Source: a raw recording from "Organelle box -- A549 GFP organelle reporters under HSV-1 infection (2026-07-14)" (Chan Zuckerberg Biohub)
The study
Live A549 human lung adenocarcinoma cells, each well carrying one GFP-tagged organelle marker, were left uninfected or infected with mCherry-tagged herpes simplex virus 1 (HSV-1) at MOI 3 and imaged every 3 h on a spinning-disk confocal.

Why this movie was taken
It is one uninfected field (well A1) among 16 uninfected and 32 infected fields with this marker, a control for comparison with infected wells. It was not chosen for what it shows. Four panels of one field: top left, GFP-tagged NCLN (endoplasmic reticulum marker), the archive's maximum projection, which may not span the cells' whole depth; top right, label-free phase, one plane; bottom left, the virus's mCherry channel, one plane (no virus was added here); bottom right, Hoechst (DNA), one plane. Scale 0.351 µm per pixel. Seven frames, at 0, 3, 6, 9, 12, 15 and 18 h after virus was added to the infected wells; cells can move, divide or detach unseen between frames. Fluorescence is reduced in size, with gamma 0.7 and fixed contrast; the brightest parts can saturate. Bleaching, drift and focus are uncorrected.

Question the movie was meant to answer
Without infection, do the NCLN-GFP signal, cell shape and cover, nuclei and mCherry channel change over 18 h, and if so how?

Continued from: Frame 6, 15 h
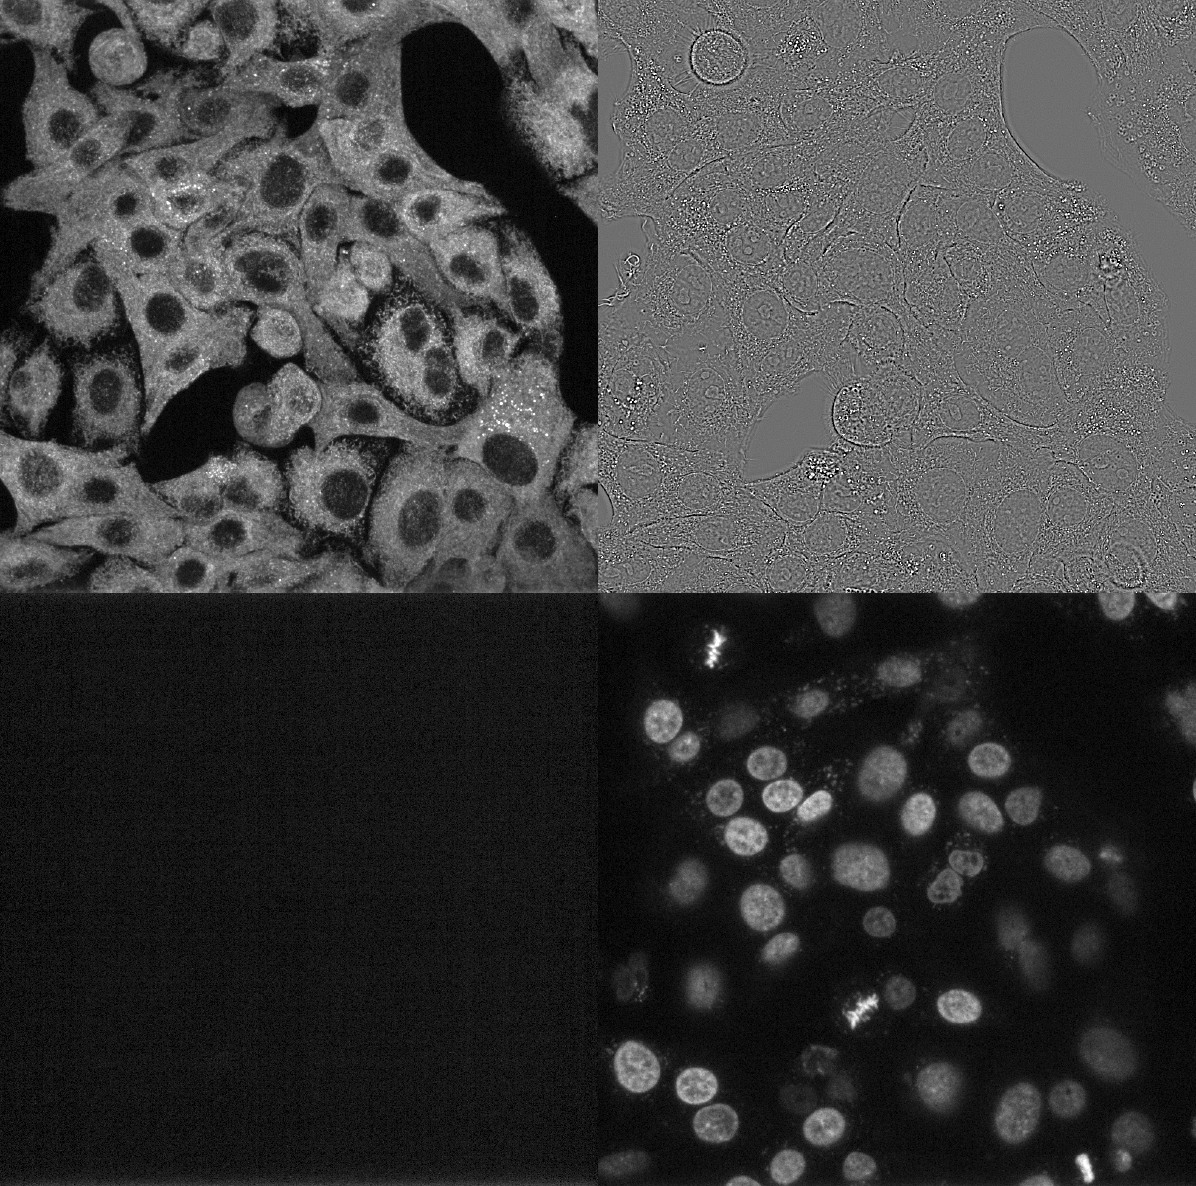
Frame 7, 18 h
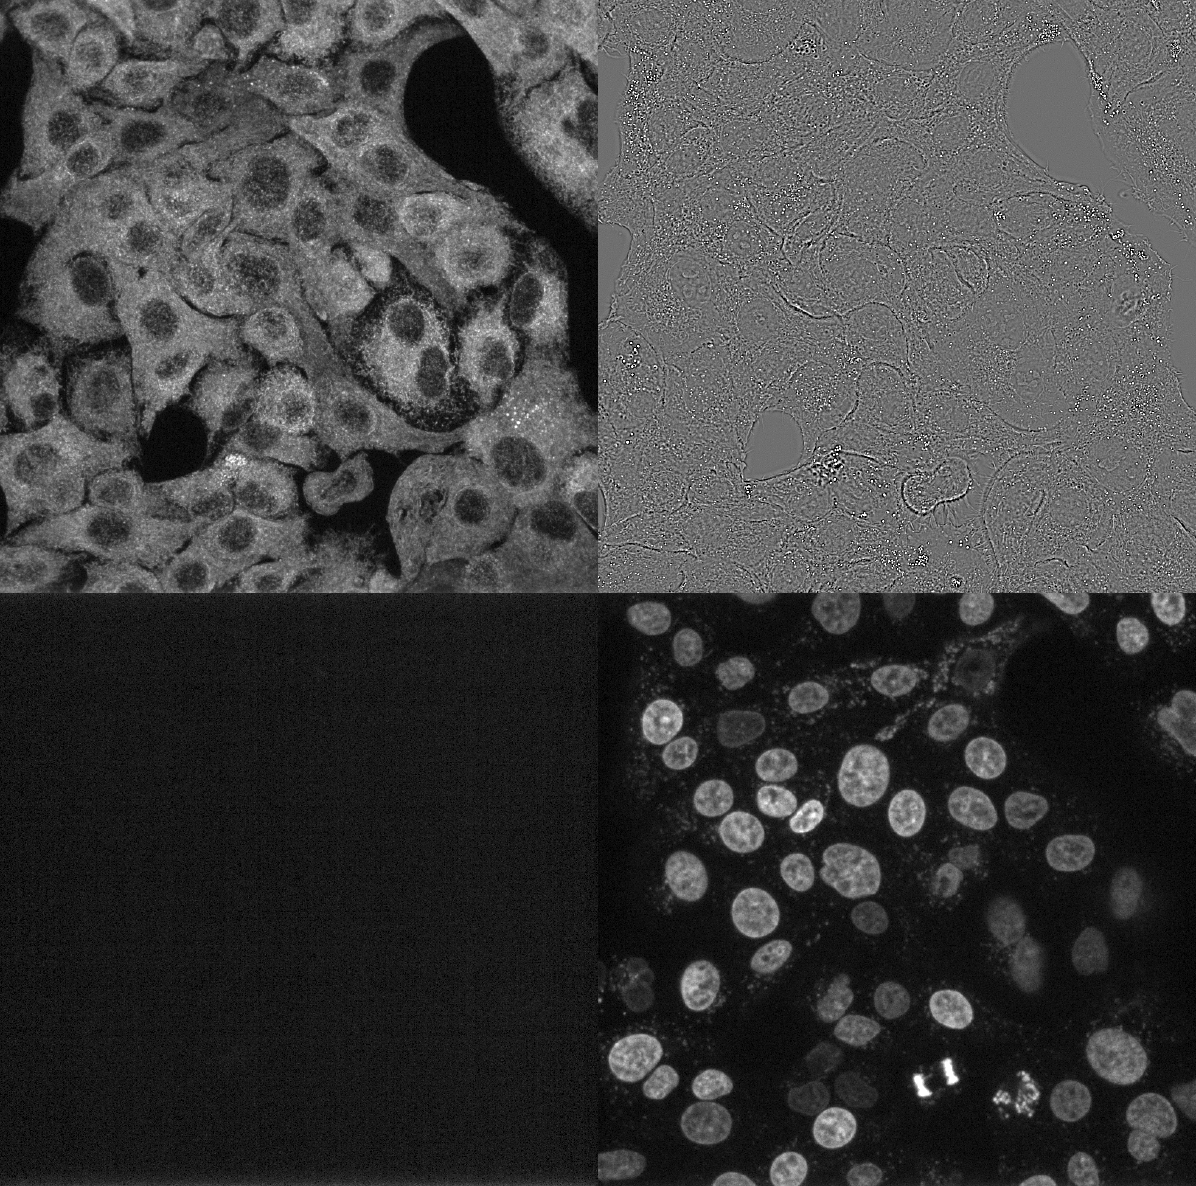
The cells are still cycling at 18 h. Below the bare gap, the large interphase cell of 15 h has traversed early mitosis within 3 h: two bright chromosome sets are separating while its waist pinches, consistent with late anaphase and furrowing, and retraction fibres anchor it. A neighbouring interphase nucleus has become clumped chromosomes in a ring-like cluster, probably prometaphase. Its smooth NCLN-free oval is now irregular gaps, again fitting envelope breakdown.

The plates beside the gap and near the top have each been replaced by paired decondensed nuclei. The gap-side daughters have flattened, helping to roughly halve the gap, from about 880 to 410 µm². The failed-division cell still holds two interphase nuclei in one NCLN mesh, which strengthens the binucleate reading.

NCLN is a few per cent dimmer than at 15 h, back at its 12 h level, with fewer bright puncta as nuclei sharpen again; focus can explain this small swing. Cytoplasmic Hoechst specks are clear near the upper gap, as at 12 h, and ring the same dim nucleus. They are perhaps mitochondrial DNA or vesicular dye, though mycoplasma is not excluded. mCherry stays at background. So without virus, cover increases and ER and nuclear shape change mainly with division.

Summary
Uninfected A549 cells grew, migrated and divided, remodelling their ER at each mitosis. At 0 h NCLN-GFP marked a grainy ER mesh around interphase nuclei. The first clear division, in anaphase or telophase at 3 h, smoothed this mesh and dimmed it around the chromosomes; by 6 h both daughters had flattened and rebuilt it. A prometaphase cell at 9 h, with ER entering its former nuclear space, gave two interphase nuclei by 12 h. Mitoses then rose: three clear ones and a probable fourth at 12 h, three plates at 15 h, and one anaphase and one prometaphase at 18 h. Dividing cells rounded up, often held by retraction fibres, then respread. Spreading joined the separate groups by 6 h, and division and spreading narrowed the bare areas by 18 h. Nuclei rose from roughly 45 to 65, although cells crossing the field edges contribute. Death was limited: one clumped, probably dying cell at 0 h collapsed by 6 h and left granular debris with DNA specks in place at 9 h; a second dead remnant lay by the bare gap from 3 h.

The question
Yes, except in the mCherry channel, which stays at background in all seven frames; the same measure rises clearly from 6 h in an infected field. Cell cover rises from about 63% to 91% of the field, and nuclear number increases (compare 0 and 18 h). Cells change shape as they migrate, and reversibly when they divide. Nuclei stay mostly smooth ovals; the strongest changes are chromosome condensation and separation (3, 9, 12, 15, 18 h). The NCLN mesh persists, reorganising in mitosis (3–6, 9–12 h). Its typical in-cell signal falls by about a fifth, nearly all by 12 h, and two other uninfected fields, one in another well, fall by a fifth to a quarter, so the drop is not special to this field. Bleaching, focus or dilution as cells grow could each cause it. Bright NCLN puncta come and go with focus, peaking in frames where nuclei are soft (3, 9, 15 h), so they are not evidence of ER change. The movie answers cell shape, cover, nuclei and mCherry clearly for this field, but NCLN amount only partly, because bleaching and focus are uncorrected. One field cannot show well-to-well variation.

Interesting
1. A large cell in anaphase at 12 h holds two nuclei in one NCLN mesh at 15 and 18 h, whereas a seam is visible between the sisters of another division at 15 h. Furrow regression could have made it binucleate and tetraploid, perhaps linked to its notched nucleus. Moderately sure; a membrane dye, anillin or tubulin marker and minute-scale imaging would show whether a boundary or midbody remains.

2. Some dim nuclei are ringed by cytoplasmic Hoechst specks, best seen in the sharper frames (0, 6, 12, 18 h), and one dim nucleus near the top persists beside bright neighbours. These cells may export or sequester dye; a small Hoechst-excluding fraction of A549 cells is rich in the transporter ABCG2 (PMC6000669). Low confidence: focus, mitochondrial DNA or mycoplasma could contribute. Test with an ABCG2 inhibitor, z-stacks, mitochondrial and lysosomal dyes, and mycoplasma PCR.

3. Two small nuclei in compact central cells replace one rounded cell's nucleus between 3 and 6 h. They reach about 110 µm² each by 12 h but are only about 93 µm² at 18 h, when the daughters of the 3 h division measure about 190 µm², and their cells barely spread. They may be arrested daughters, damaged, or squeezed by neighbours. Low confidence; lineage imaging with FUCCI, p21 and caspase reporters would distinguish these.

